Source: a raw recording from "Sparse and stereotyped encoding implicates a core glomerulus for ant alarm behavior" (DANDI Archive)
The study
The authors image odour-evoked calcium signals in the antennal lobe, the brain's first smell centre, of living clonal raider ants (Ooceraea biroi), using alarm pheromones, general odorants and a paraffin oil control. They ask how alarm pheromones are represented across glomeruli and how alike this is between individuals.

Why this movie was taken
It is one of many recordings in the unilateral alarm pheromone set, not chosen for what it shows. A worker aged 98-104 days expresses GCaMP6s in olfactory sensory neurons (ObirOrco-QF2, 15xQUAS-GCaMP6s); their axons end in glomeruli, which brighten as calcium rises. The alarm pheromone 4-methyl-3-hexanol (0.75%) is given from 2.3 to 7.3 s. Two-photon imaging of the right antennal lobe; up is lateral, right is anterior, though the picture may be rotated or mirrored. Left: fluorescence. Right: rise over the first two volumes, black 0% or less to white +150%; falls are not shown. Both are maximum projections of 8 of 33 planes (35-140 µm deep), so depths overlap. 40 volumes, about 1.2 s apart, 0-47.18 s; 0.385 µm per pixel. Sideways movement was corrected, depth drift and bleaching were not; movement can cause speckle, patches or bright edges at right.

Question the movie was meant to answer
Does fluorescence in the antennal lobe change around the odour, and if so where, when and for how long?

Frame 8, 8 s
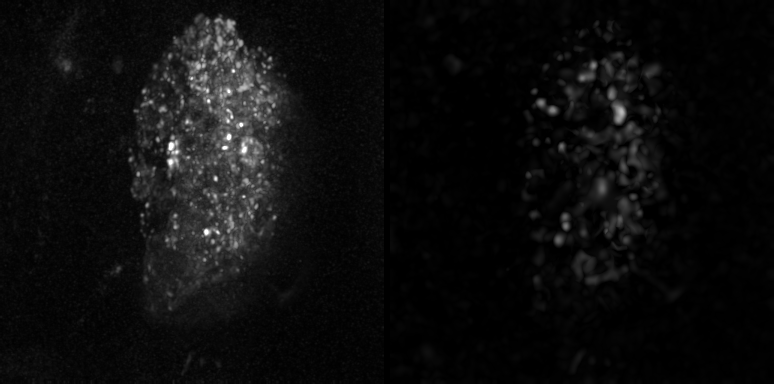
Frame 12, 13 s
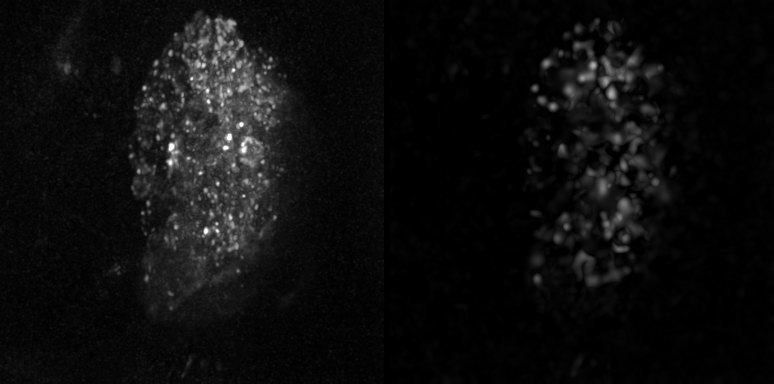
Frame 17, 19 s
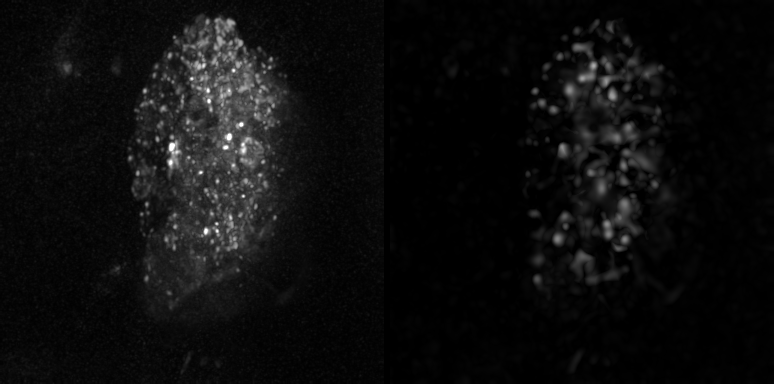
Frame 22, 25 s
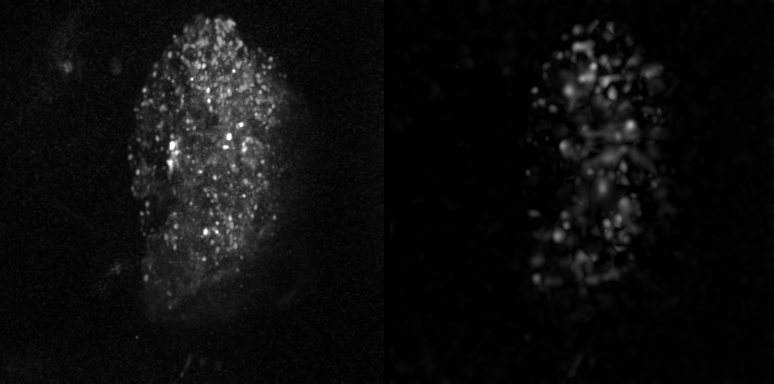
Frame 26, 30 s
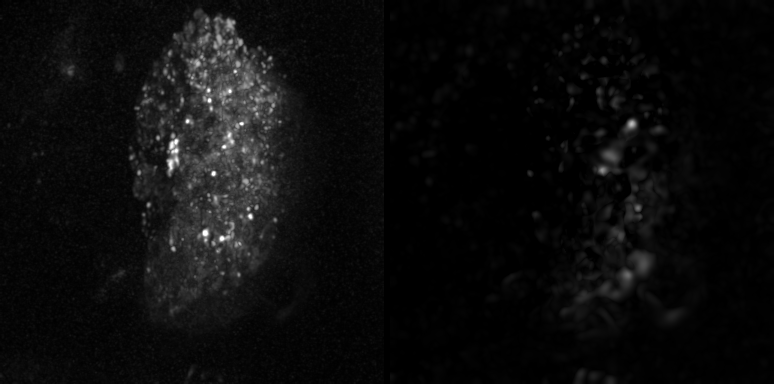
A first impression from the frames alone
Sensory terminals respond sparsely at the odour and stay raised about fifteen seconds after the pulse. Seen: the pair changes little to 5 s, rises over 6-8 s, stays bright to about 23 s and is almost gone by 29 s, before the brain shift. The earlier notes report the same pair with similar timing in two other recordings of this ant, with two alarm pheromones. Known: a GCaMP6s transient after brief firing normally decays within a few seconds, so a plateau this long needs continued calcium entry. Inference: residual odour, slow receptor deactivation or sustained firing maintains input in one or two glomeruli. The pair may be a shared alarm pheromone channel in this ant. Depth offset remains a rival because many patches persist over the same period.

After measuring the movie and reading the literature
Alarm-scent response outlasts a five-second pulse
In one ant's first smell centre, two neighbouring spots of sensory nerve endings brighten a few seconds after an alarm scent is switched on and stay bright for well over ten seconds after it should have ended, in all three recordings of that ant that were opened; lingering scent could explain the long tail, and no scent-free recording was available to compare.

The two spots do respond around the odour. In the main movie a pair 5.0 µm apart is near baseline to frame 5, starts to rise at frame 6, reaches full brightness at frame 8, stays bright to about 25 s and is nearly gone by 30 s. The lobe drifts and many patches brighten, so this needed controls. The pair's steps rank second and third of 106 peaks, no random lobe point of 4,000 shows the same step and plateau, and raw fluorescence rises 1.4-1.6-fold over its surround. Frames 8 and 10 match frame 6 closely in the surround, yet the pair is three times brighter.

It repeats in 3 of 3 recordings of this ant, at the registered place with the same spacing, for two alarm odours. The strength varies: with 4-methyl-3-heptanone the pair gives the two largest steps of 92; in the second hexanol trial it ranks only fifth and sixth of 115, and about 1% of random points do as well. No paraffin-oil, no-pulse or general-odour movie was offered, so specificity to alarm odours is untested.

The long tail is seen in 3 of 3, with half-times of 24-36 s on the clip's clock. Its exact length is not secure. In the main movie the fall includes a step at frame 23 that coincides with a local image change; at frame 24 the surround has recovered and the pair is still low, so most of the response had ended. In the second hexanol trial drift is larger in the late plateau. The heptanone trial decays gradually, and a steadier 3% recording of another ant shows seven odour spots with half-times of 14.5-24 s. Slow decay is therefore not special to this pair. Responses also begin a few seconds after the nominal onset, so the odour probably arrives and leaves late (inference).

A possible contrast failed. In the main movie another site halves by 12 s, which would suggest timing that differs between channels, but it did not repeat in the second hexanol trial. I withdraw that argument. Residual odour, slow receptor shut-off, sustained firing and slow calcium clearance all remain, with residual odour the simplest.

The display could exaggerate the event: it takes the largest change across planes against two baseline volumes. It does not explain a step that repeats at one site, though a change of plane in the projection is not wholly excluded.

The source paper could not be opened. The nearest paper opened, PMC11265976, describes the few alarm glomeruli and, by its caption, plots their time courses; prolonged sensory axon calcium after odour is known in Drosophila. I judge this an ordinary alarm-odour response with an unexplained but not unusual slow decay.

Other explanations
1. Depth drift makes the whole event (about 7%). For: many patches persist, lobe mean raised, surround correlation with baseline falls from 0.87 to about 0.6. Against: state-matched frames, raw ratio, 3 of 3 registered repeats.
2. Real response with plateau length distorted by drift (about 45%, compatible with the best explanation). For: step down at frame 23; in rec_15997842 the late-plateau surround matches pre-odour frames only at r 0.78-0.81. Against: gradual long decay in the heptanone trial and in the steadier 3% recording of another ant.
Causes of the tail, if real (shares sum to about 100%):
3. Lingering or late odour (about 60%). For: late onset; in the steadier recording all 7 odour spots decay slowly, half-times 14.5-24.2 s, the largest one saturated. Against: site (112,231) in the main movie halves by 12.1 s, but it did not repeat in the second hexanol trial (step 16, matched by 78% of windows), so this is weak.
4. Receptor- or glomerulus-specific slow shut-off or sustained firing (about 20%). For: the two spots keep 0.19 and 0.42 of peak late in the heptanone trial. Against: drift could do this, and slow decay is not special to the pair.
5. Slow terminal calcium or indicator (about 20%). Established knowledge gives GCaMP6s seconds, not tens of seconds, after brief firing.
6. Air-pulse response (about 5% for the event): no paraffin movie; the companion's Methods confirmed constant baseline under paraffin, in later ants.

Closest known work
PMC11265976 (opened), nearest: same species, sensor, laboratory and method; alarm glomeruli with time courses over the whole recording, and a slower decline of the 3-hexanone response in PGb of old ants. Differs: other ants, 3% or 48%; I found no statement on how long 4-methyl-3-hexanol responses outlast the pulse.
PMC10334690 (tried, not openable): source paper.
PMC5960692 (opened, passages): Drosophila sensory axons with 'prolonged' calcium responses outlasting a 10 s odour, with photoionisation-checked pulses; same phenomenon in another insect.
PMC6581506 (opened, passages): Drosophila sensory terminal calcium sustained during long stimulation; not after offset.
PMC4994068 and PMC3499765 (not opened; search text only): leads on temporal dynamics.
What is left as new: only the place and duration of this pair at 0.75% in one ant.

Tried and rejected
Drift as sole cause: tested by peaks, random points, raw ratio, matched image states and registered repeats; rejected for the onset, kept for the end of the plateau. Saturation: rejected. Processing: the right panel takes the largest dF/F over 8 of 33 planes against only two baseline volumes, which inflates any patch and can switch planes; it could make the background patches and exaggerate plateau height. The left panel is a separate display of intensity and shows the same step, but it too is a maximum projection, so a plane switch is not wholly excluded. Fast-decaying comparison site (112,231): does not repeat in rec_15997842; dropped as evidence for channel-specific timing and as a candidate PGa. Naming the pair PGb: fits its answer to both odours, but four other alarm glomeruli are known and no anatomy was matched; not claimed. One or two glomeruli: open. rec_15993783 and rec_16001571: jumps of 100 levels or more between volumes; not usable.

